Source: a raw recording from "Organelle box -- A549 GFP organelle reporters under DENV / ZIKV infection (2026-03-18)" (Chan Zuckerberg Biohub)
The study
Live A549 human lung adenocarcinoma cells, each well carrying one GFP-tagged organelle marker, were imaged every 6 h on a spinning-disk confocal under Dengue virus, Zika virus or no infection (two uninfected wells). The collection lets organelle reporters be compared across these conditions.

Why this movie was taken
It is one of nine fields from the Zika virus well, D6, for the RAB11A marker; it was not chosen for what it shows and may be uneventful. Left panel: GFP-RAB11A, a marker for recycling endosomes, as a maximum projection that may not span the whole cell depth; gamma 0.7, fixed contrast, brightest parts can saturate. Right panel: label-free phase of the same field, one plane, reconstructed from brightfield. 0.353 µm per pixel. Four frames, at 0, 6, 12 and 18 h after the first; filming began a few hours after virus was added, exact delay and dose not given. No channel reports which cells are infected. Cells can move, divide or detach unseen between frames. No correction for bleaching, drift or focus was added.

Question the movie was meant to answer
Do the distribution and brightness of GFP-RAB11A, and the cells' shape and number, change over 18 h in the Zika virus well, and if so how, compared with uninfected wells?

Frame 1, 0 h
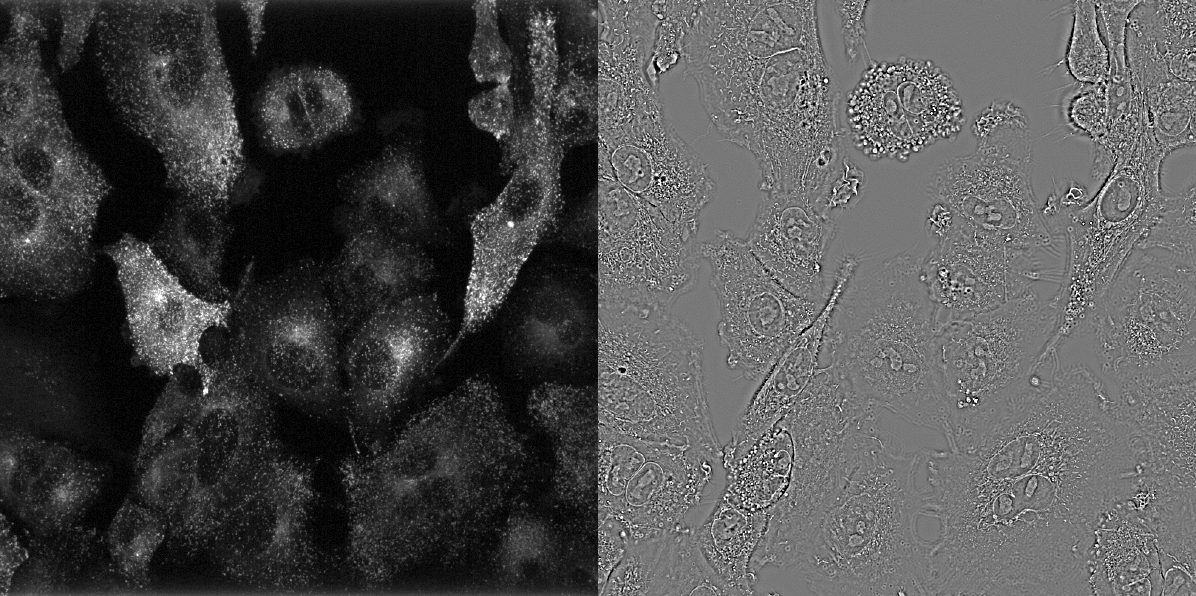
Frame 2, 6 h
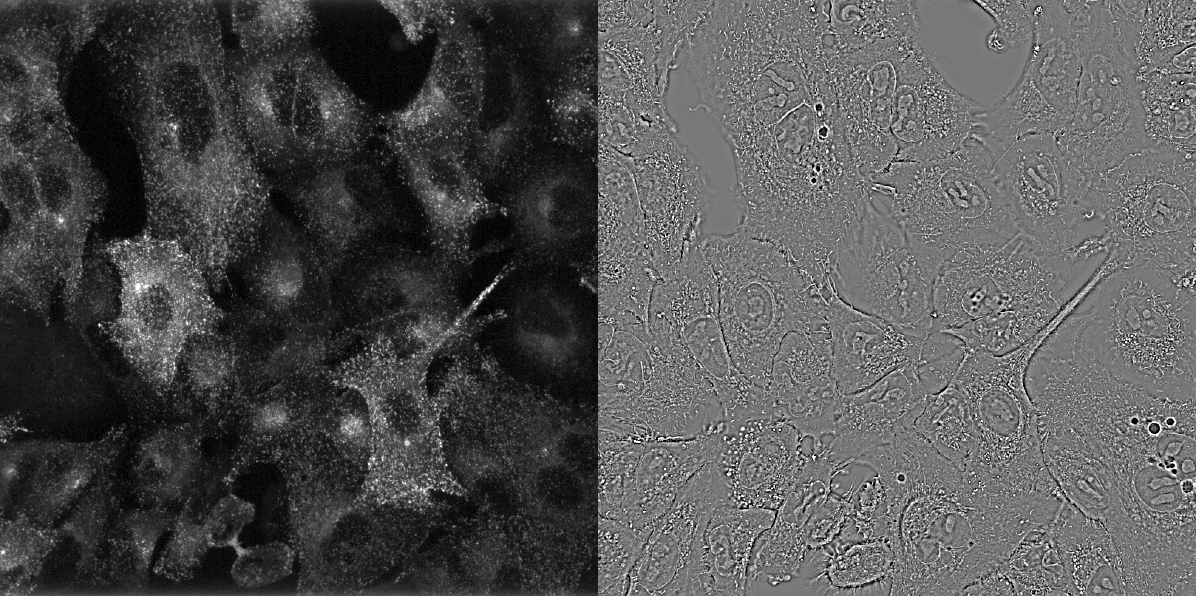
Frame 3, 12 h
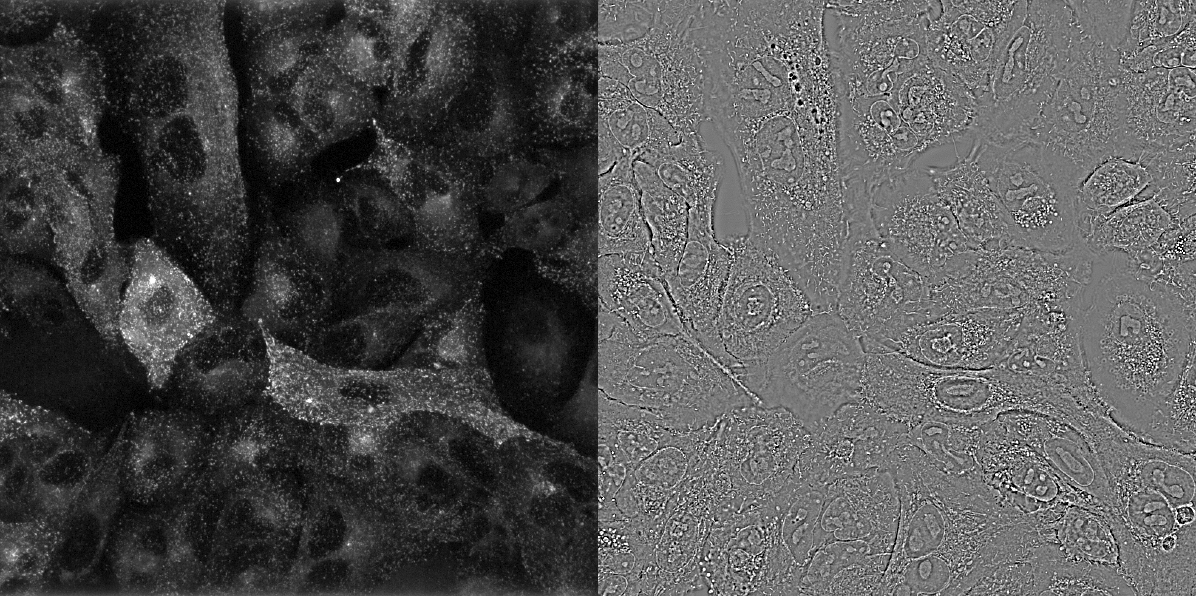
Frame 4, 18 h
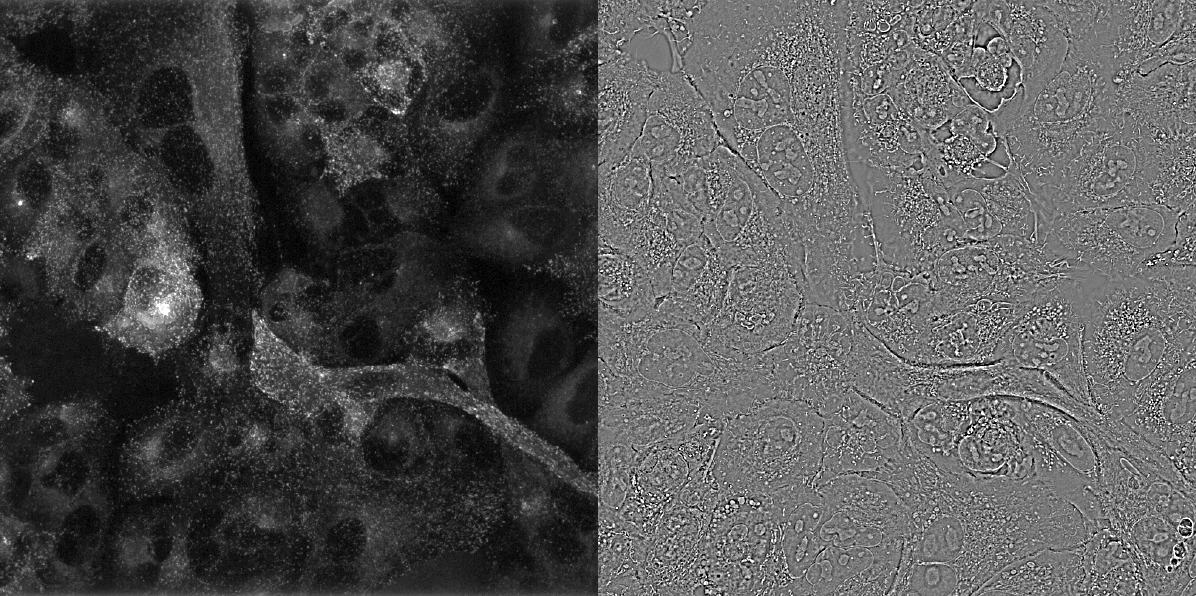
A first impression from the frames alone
Two adjacent cells acquire large, smooth-edged clear compartments around compact granular bodies. Seen: at 18 h two neighbouring cells have condensed granular bodies bordered by large clear spaces with sharp scalloped edges in phase; these were absent from this place at 12 h. In the upper one RAB11A concentrates in the body and also marks the outer edge, so the periphery still carries labelled membrane although the clear spaces hold less. Known: Zika can cause massive ER-derived vacuolation in other cells (PMC9555206). Inference: a retained RAB11A rim is easier to explain by fluid-filled spaces inside the cell, or by retraction that leaves the cell edge attached, than by simple shrinkage. Viral cytopathic change, macropinocytic swelling, detachment and early death all remain possible.

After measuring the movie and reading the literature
Zika-well cells gain large clear spaces by 18 h
Between 12 and 18 h, six cells in three fields of one Zika virus well showed large, smooth clear spaces around a compact centre, which may be the vacuole-forming damage already described for Zika virus in other cell types, though shrinking cells could look similar.

The tests that would settle this are missing: depth stacks, an ER or membrane marker, viral antigen, frames between 12 and 18 h, and a second Zika well. What follows is what the pixels show.

By 18 h, two adjacent cells in this field look very different from anything at that place six hours earlier. Each has a compact grainy body and nucleus with large, smooth, sharp-edged clear spaces around it. The first reader saw this correctly. In the upper cell RAB11A is strongest in the body (86) and marks the outer edge (59), while the clear spaces hold 15-51; bare substrate gives 1.4-3.4. They are not simply holes onto glass, although a projection cannot say whose signal it is.

The most telling cell is in another field of the same well. In ZIKV_1 a broad binucleate cell, matched by position and shape, is unremarkable until 12 h. At 18 h it has four main walled lobes (16-66 µm²) crowded around its nuclei, with lamella beyond them. GFP in the lobes is 3.8-5.5 against 16-21 nearby. That geometry favours internal vacuoles. A third Zika field has three further examples. In all, six clear cells occur in three of three Zika fields, and none in two uninfected fields and one dengue field.

Several results count against a firm reading. The strong geometry is one cell of six, and the RAB11A pattern is one cell of six, a different one. In ZIKV_6 one lobe is no dimmer than its body (22.4 against 18.7), and one site already had small clefts at 12 h. A pocket beside a contracted uninfected cell has GFP and phase texture like some of the lobes (19.4 and 19.4). Scoring was by eye and not blind, cells per field were not counted, and both detectors failed. Zika fields also look more crowded, and virus cannot be separated from well.

I put intracellular vacuolation in cells of the Zika well at about 0.5, and retraction or early death at about 0.3. Infection of these cells, viral cause and ER origin are untested. The RAB11A rim does not decide between them. Papers I opened describe massive ER-derived vacuolation with Zika in HeLa cells, fibroblasts, astrocytes and neural progenitors, and vacuolization in myoblasts; the original report was unreadable here. Zika replication vesicles gather beside the nucleus in A549, a possible but untested identity for the granular body. The dataset has no paper. This is best filed as a possible new example of a known effect.

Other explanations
1. Retraction of a dying or rounding cell, leaving attached edges and spaces filled by medium or spanned by neighbours: about 0.3. For: compact granular body, radial strands (ZIKV_6 520,105), pockets next to contracted cells in uninfected1_0 with similar GFP and phase SD. Against: the ZIKV_1 cell keeps lamella outside walled lobes.
2. Macropinocytic/methuosis-like or endosomal swelling, not virus-specific: about 0.12. For: A549 is K-Ras mutant and vacuolates this way under a drug (abstract); RAB11A on one rim. Against: no RAB11A-lined lobes in ZIKV_1; no clear case in uninfected fields opened.
3. Cell-in-cell engulfment or overlying cells: about 0.05. For: round bodies within rings in ZIKV_6. Against: in ZIKV_1 the centre holds the cell's own two nuclei.
4. Reconstruction, focus or projection artefact: about 0.03 for the clear spaces themselves. Out-of-focus round cells look different and the main upper rim is also in GFP. Projection remains a real limit on whose GFP is seen.
The RAB11A rim alone does not separate vacuole from retraction.

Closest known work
Nearest opened: PMC9555206 (passages), Zika-induced vacuoles in neural progenitors by EM, which also states massive vacuolization and paraptosis-like death in Zika-infected HeLa cells, fibroblasts and astrocytes. Same: vacuoles after Zika exposure. Differs: cell type, scale, infection established there.
Its source, Monel et al. 2017, EMBO J, PMC5470047: NOT readable here.
PMC6971992 (review, passages opened): ER-derived vacuoles by time-lapse and EM. PMC7508361 (passages opened): strong vacuolization at 48 h in infected human myoblasts.
PMC13288479 (passages opened): Zika/West Nile replication vesicles gather on one side of the nucleus in A549; might explain a compact granular body; no vacuole passage returned.
PMC9431523 (passages opened): Zika cytopathic effect in A549 by impedance and low-power images; no vacuole passage returned. PMC10754076 (opened, no match for vacuoles or A549). PMC5850360 (opened, no vacuole passage). PMC9267113 (abstract only): drug-induced methuosis in A549.
Left as possibly new: the A549 setting, the few large lobes, and RAB11A position in one cell.

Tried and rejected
Two automatic detectors missed visible cases and were discarded. Shuffled tiles were discarded as a blind test. The first 12 h 'cell-free gap' ROI was misplaced and redone. Open substrate was rejected for the main clear zones (GFP 15-51 against 1.4-3.4), though layered neighbours could supply that signal; it is not fully rejected for ZIKV_1 lobes (3.8-5.5). Phase texture was dropped as a discriminator because an uninfected pocket gives a similar SD (19.4). Mean phase grey was not used.

